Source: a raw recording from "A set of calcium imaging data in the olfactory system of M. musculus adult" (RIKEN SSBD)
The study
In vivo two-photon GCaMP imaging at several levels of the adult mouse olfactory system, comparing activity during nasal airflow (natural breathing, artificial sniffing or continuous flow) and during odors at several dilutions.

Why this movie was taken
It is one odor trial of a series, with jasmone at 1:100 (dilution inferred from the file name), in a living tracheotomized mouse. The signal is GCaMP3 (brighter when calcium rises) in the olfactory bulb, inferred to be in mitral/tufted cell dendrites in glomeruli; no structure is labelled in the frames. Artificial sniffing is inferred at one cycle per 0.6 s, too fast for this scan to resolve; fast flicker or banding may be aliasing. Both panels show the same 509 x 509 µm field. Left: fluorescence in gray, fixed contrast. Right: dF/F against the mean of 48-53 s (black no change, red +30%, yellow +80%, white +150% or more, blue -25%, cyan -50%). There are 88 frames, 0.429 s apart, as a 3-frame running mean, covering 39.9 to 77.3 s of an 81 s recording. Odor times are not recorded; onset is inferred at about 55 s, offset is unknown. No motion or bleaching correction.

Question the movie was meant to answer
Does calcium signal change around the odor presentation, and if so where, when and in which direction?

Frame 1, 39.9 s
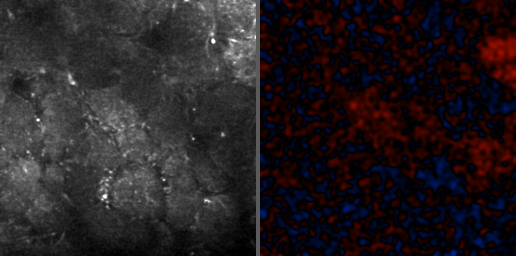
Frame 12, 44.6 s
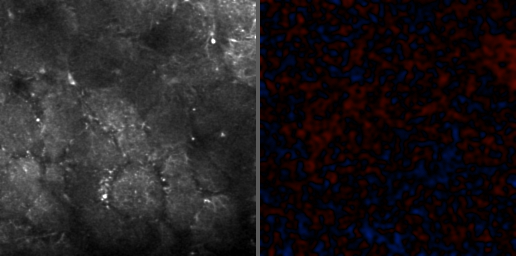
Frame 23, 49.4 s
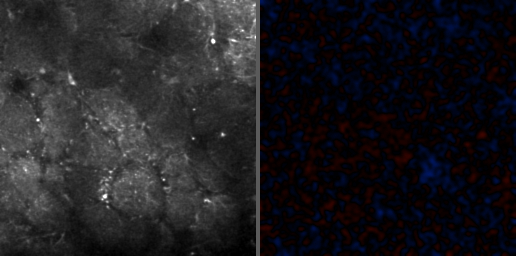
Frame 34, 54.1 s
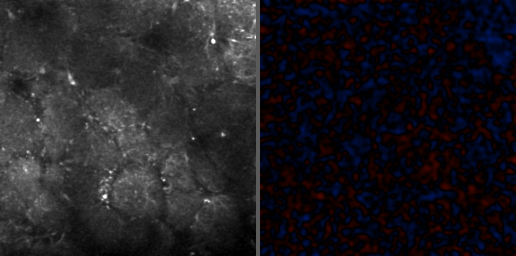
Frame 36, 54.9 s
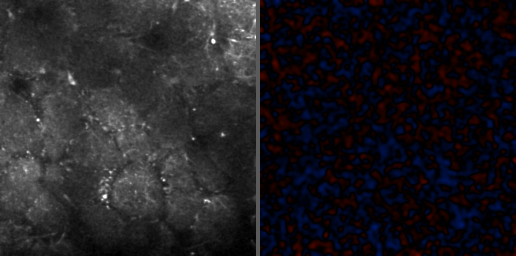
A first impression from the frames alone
Glomeruli with visible pre-odor activity are mostly the ones that later go below baseline. Seen: the patches raised before the odor overlap later negative areas. The edge neuropil (39.9 s, 44.6 s) becomes the suppressed area beside the corner glomerulus. The central patch (39.9 s, 41.6 s) overlies the elongated glomerulus. The lower corner patch (40.8 s, 45.1 s) goes weakly negative after about 69 s. The middle glomerulus fluctuates before the odor and ends about 10% below reference. The tuft below the elongated glomerulus shows no comparable pre-odor activity and rebounds instead. Known: mechanosensitive sensory axons give airflow-driven activity, and a negative dF/F needs some baseline activity to remove. Inference: jasmone may leave a lasting loss of airflow or spontaneous drive, so the after-odor map would be partly the inverse of the airflow map. The notes treated baseline rhythm and suppression separately. Caveats: one patch at the lateral side, active at 39.9 s, shows no clear undershoot. A floor effect could also produce the link, because only tonically active tufts can show a drop.

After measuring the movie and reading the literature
One sniff-following glomerulus goes quiet after odor
In one field of a mouse olfactory bulb, all four regions that pulsed with artificial sniffs before the odor were dimmer afterwards, but only one of them clearly dimmed beyond its slow earlier decline and lost its pulse in all three trials, while a neighbour gained a pulse.

The general claim fails its most important available test. Glomeruli active before the odor do tend to end dimmer, but once each region's slow pre-odor decline is subtracted the link across the map is gone (97 segments, rho 0.00; 1 of 8 rhythmic segments still below -5% in all trials). Tests that would settle cause, with airflow off or sensory axons imaged, are not in these files.

The reader's cue was also weak. The early glow over the elongated glomerulus is +6%, +2% and 0% in the three trials, and the most restless 'middle' glomerulus shows no consistent undershoot.

What survives is narrower. Artificial sniffs every 0.6 s, sampled every 0.4295 s, should appear as a false rhythm at 0.66 Hz. That rhythm is present before the odor in four regions. Its phase shifts about -1 degree per scanned row in the three tested, as expected for real 1.67 Hz activity and not for a real 0.66 Hz wave. Without trend correction, 8 of 8 rhythmic segments, all within those four regions, end below -5% in every trial, against 5 of 89 others. But a non-sniff frequency predicts undershoot almost as well in these segments, unlike in small tiles.

Only the elongated glomerulus, 1 of the 4, clearly dims beyond its trend in 3 of 3 trials and keeps just 3-21% of its rhythm. The rhythm falls during the odor, so this is not only an after-effect. The edge keeps 80-93% of its rhythm and the lower corner 55-92%; the lower-end tuft is mixed. A left neighbour that stays bright gains rhythm about three- to six-fold, whereas the right neighbour brightens without it.

Could processing create this? The running mean passes only 19% of the sniff rhythm and aliasing hides its true speed, but both act equally on all places and times, so they cannot make one region lose rhythm while its neighbour gains it. The color panel was not used for measurement; gray values were gamma-inverted, unsubtracted detector offset shrinks percentages, and drawn boundaries are approximate. Choosing 48-53 s as reference while signals slowly fall does favour the reader's pattern.

Loss of sniff drive, receptor inhibition and dendritic inhibition remain untested causes. The nearest opened paper, PMC8059884, finds that suppressed mitral/tufted calcium usually follows reduced glutamate input. What is left as new is one glomerulus losing, and one neighbour gaining, clean-air sniff locking, in one animal and one odor. The presumed source paper could not be opened.

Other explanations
1. Slow decline (bleaching, slight axial drift, or activity running down) raises early and lowers late values. Accounts for much or all of the weak dips in edge, lower corner and lower-end tuft: corrected values edge +5/+8/+11%, lower corner 0/+1/-9%, lower-end tuft -7/-8/-3%. About 65% as main source of the map-wide link; under 5% for the elongated glomerulus.

2. Floor effect: only tonically active tufts can show a drop. Fits 8 of 8 against 5 of 89 uncorrected. Does not itself explain rhythm vanishing in the elongated glomerulus but staying in the edge. Baseline brightness and initial response do not remove the uncorrected link (partial -0.37). About 30% contribution.

3. Dendritic inhibition with sensory input intact: would also quench rhythm and baseline in the elongated glomerulus. Not excluded; about 35% for that glomerulus.

4. Sniff-coupled motion or brain pulsation: unlikely (about 5%). Phase differs between regions, rhythm appears in odor-excited glomeruli, and drift is at most 0.2 px; sub-pixel movement within a sniff was not measured.

5. Noise: rejected for the elongated, edge, lower-corner and left-tuft rhythms, present above off-frequency level in each trial.

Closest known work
NEAREST, PMC8059884 (passages opened): suppressive mitral/tufted calcium responses nearly always accompany reduced glutamate input, attributed to OSN adaptation, receptor inhibition or loss of ongoing drive. Same: suppression as loss of excitation. Left as new: in one glomerulus the clean-air sniff rhythm disappears with a lasting undershoot, while a neighbour gains rhythm, in 3 of 3 trials.
PMC13116878 (passages opened): glomerulus-specific basal activity, partly airflow driven, said to allow graded decreases by odor. Same floor logic; awake mice, no comparison of sniff locking with after-odor undershoot in the passages read.
PMC7378796 (passages opened): sniff locking of OSN, mitral and tufted signals; loss after odor not seen in passages read.
PMC11908152 (passages opened): excited and suppressed mitral/tufted glomeruli; model includes lateral inhibition of spontaneously active input.
PMC4585128 (opened; abstract): habituation after long odor attributed to reduced peripheral input; measures later responses.
PMC7335155 (passages opened): OSN antagonism and inhibitory responses; different question.
PMC5179112 (opened): no matching passage.
PMC5719977 (abstract only): mitral adaptation to background odors.

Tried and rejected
Map-wide rule: rejected after trend correction, rho 0.00 and 1 of 8 rhythmic segments. Frequency specificity: clear in tiles but not in segments, where off-frequency amplitude gives rho -0.34. Broadband pre-odor SD as predictor: rho -0.36, p = 0.11; 'middle' and lateral patches are counterexamples. Pre-odor slope: inconsistent, -0.01 to +0.30. Early raised patches: only the edge repeats clearly. Initial response size as predictor: rho -0.17, p = 0.11; brightness: -0.15, p = 0.13. Row-phase slopes in odor-window top, upper-left and bottom regions were scattered or off prediction. One segmentation attempt failed on a library argument.

